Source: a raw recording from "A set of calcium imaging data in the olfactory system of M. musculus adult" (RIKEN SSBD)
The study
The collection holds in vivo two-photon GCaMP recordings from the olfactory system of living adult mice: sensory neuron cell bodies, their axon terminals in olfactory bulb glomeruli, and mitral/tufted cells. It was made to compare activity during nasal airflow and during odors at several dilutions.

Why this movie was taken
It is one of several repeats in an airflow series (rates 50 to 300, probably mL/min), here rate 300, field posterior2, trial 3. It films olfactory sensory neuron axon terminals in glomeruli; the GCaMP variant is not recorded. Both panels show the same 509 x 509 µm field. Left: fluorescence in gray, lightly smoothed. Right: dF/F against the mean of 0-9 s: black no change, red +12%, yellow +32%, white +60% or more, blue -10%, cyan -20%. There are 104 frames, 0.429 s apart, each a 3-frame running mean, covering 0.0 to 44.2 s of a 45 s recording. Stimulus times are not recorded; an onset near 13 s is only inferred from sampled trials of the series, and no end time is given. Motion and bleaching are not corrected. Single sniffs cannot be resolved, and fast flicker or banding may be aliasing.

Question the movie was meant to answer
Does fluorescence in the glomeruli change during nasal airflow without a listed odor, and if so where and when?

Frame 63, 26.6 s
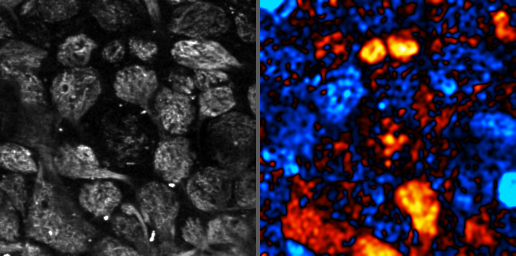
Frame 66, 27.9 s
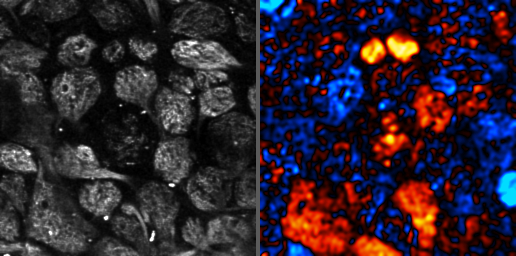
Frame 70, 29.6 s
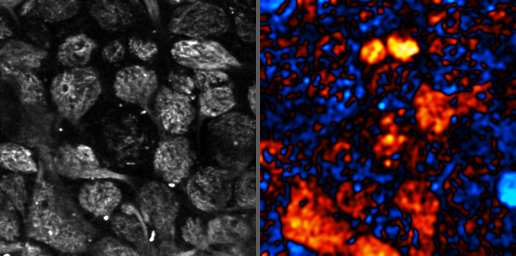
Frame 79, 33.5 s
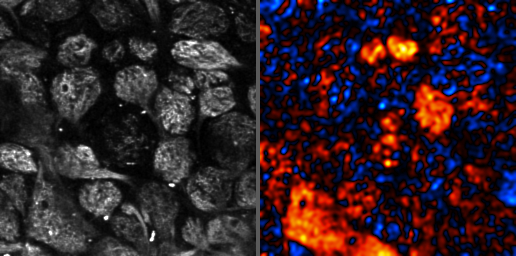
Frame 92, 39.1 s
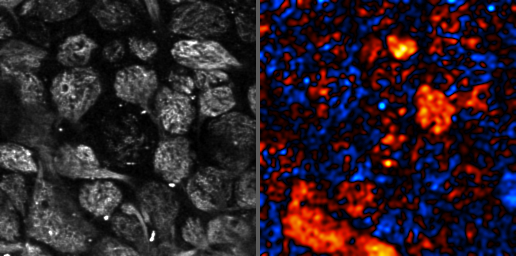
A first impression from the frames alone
Early, adapting responders regain calcium after the shared fall and hold a plateau. Seen: both fall to about 0-4% dF/F near 25 s, then rise again from about 25.7-27 s to about 10-16%, and stay raised to the end while the lower-centre glomerulus decays smoothly. Established: GCaMP unbinding and calcium extrusion cannot produce a second rise. Inference: after airflow, axons recovered from adaptation may be re-driven by normal breathing or residual odor, or an after-inhibition may lift. A plateau above the pre-stimulus level would mean baseline drive in these receptor types is reset for many seconds.

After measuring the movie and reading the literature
Smell nerve endings rebound after nasal airflow ends
In one field of one mouse, calcium in two smell-nerve clusters that had faded during an air stream rose again for several seconds after the stream seemed to end, and so did most clusters that the air stream had quietened.

What could not be tested comes first: there are no breathing or valve traces and no zero-flow trial, so the cause of the rebound, and even the end of airflow near 24 s, are inferred.

The second rise itself is seen. The large lower-left glomerulus falls from about 0.78 dF/F to 0.08 at 25.7 s and climbs to 0.23; the one right of centre falls from 0.47 to about zero and climbs to 0.21, both with a time constant near 2 s. The lower-centre glomerulus only decays. The rise passes a fixed threshold in 6 of 6 movies for the first and 5 of 6 for the second, and the rebound map correlates at 0.96 with each other 300 trial. All movies show the same field.

It is unlikely to be an artefact. The rise is in absolute fluorescence, lasts far longer than the 3-frame average, has glomerular borders, and occurs without reversal of drift or texture. Four dark gaps barely change; one brighter gap beside suppressed glomeruli does rise, so haze may add a little there.

The reader's framing is too narrow. In 30 hand-drawn boxes, 12 rebound in the main movie: 7 of 8 that airflow suppressed, 3 of 3 strong adapters, 0 of 4 partial adapters, 1 of 8 sustained responders and 1 of 7 others. Decline during airflow predicts the rebound only modestly across boxes (rho 0.44), less than image segments had suggested (about 0.7). The level at flow end predicts it better (rho -0.84), partly because boxes still high are decaying and could mask a rebound.

The claim of a reset baseline is weak. The glomerulus right of centre ends at similar absolute levels in the 300 and 200 trials, while its starting level varies; where it started highest it ended slightly below baseline. The lower-left one drifts down, and ends below baseline in the 50 trial.

My reading is that airflow lowers ongoing activity in some glomeruli, including a few it first excites, and that this lifts over seconds. Against it, one suppressed reference pair does not explain the two glomeruli, and another explains them only in part. Resumed breathing or residual odor could supply the drive.

The likely source, Iwata et al. 2017, could not be opened. The nearest paper I opened describes post-odor pressure responses in lateral-bulb OSN glomeruli caused by a vacuum (PMC6768483). What remains new is a seconds-long rise without a known new stimulus, mainly in suppressed glomeruli, counted in one field.

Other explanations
1. Re-drive by resumed breathing or residual odor (25%). For: LL, RC and sometimes L150 stay above baseline for over 10 s. Against: most suppressed glomeruli merely return to baseline. Cannot be excluded without breathing or valve traces, and may act together with the first explanation.
2. True off-response or reset of basal drive (12%). For: RC and LL each end above baseline in 5 of 6 movies. Against: in the 300/200 movies RC's level at 40-44 s spans 253-285 display units while its baseline spans 214-292; in trial 1 the baseline was highest and RC ended slightly below it. Between-trial focus is a caveat.
3. Focus, shift, bleaching or out-of-focus light (5%). Against: sharp borders, opposite signs in neighbours, map r 0.96, no drift or texture reversal; four truly dark gaps change by under 5 units from trough to plateau while LL and RC gain 24-46. For: a brighter gap between suppressed glomeruli (dark4) gains 12-17 units, so haze could add to neighbouring boxes; a small focus change at onset is likely.
4. Averaging, baseline division or excerpting (under 3%). The 3-frame running mean smears about 0.4 s, too little; the rise is present in absolute fluorescence, so division does not create it; only about the last second is missing. Percent size and 'above baseline' do depend on baseline and display offset.

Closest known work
Nearest: PMC6768483 (passages read): OSN glomeruli of the lateral bulb, GCaMP6f, some responding at vacuum onset after odor, shown with clean air to be a pressure response. Same: post-stimulus OSN-terminal responses without odor. Differs: driven by a new vacuum stimulus. What is left as new here: a seconds-long rise with no known new stimulus, mainly in glomeruli suppressed by airflow.
PMC13116878 (passages read): ongoing glomerular activity is partly endogenous and airflow-driven, lowered by nostril plugging; measured over minutes, no post-airflow rebound in passages read.
PMC4585128 (passages read): OSN-level habituation after 30 s odor, recovering over minutes; test pulses, no second rise.
PMC7335155 (passages read): odor-evoked inhibition in OSN glomeruli and cell bodies; no rebound in passages read.
PMC8059884 (passages read): adapting and suppressive glutamate signals in glomeruli. PMC6597857 (passages read): small transients after odor attributed to incomplete clearance; clean-air suppression in tufted cells. PMC9352350 (passages read): OSN adaptation mentioned only.

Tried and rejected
'Early, adapting' as the rule: rejected. Suppressed boxes rebound as often, and 0 of 4 partly adapting boxes do. Segment result (rho 0.67-0.75 in 300/200 movies, 0.54 for the 50 movie) weakened to 0.44 in boxes. Initial response size: negative in segments (-0.28 to -0.43) and in boxes (-0.69). Mean of Rblue and R252 as a shared suppression trace: usually no gain. Focus or drift as the cause. Rise-tau fits in slow suppressed glomeruli vary from 2 to 14 s and are not relied on. Limits: boxes were drawn by hand after seeing the maps, so counts are not a random sample. A segmentation call failed and was rerun; the last literature search was refused at the limit, so coverage is incomplete.

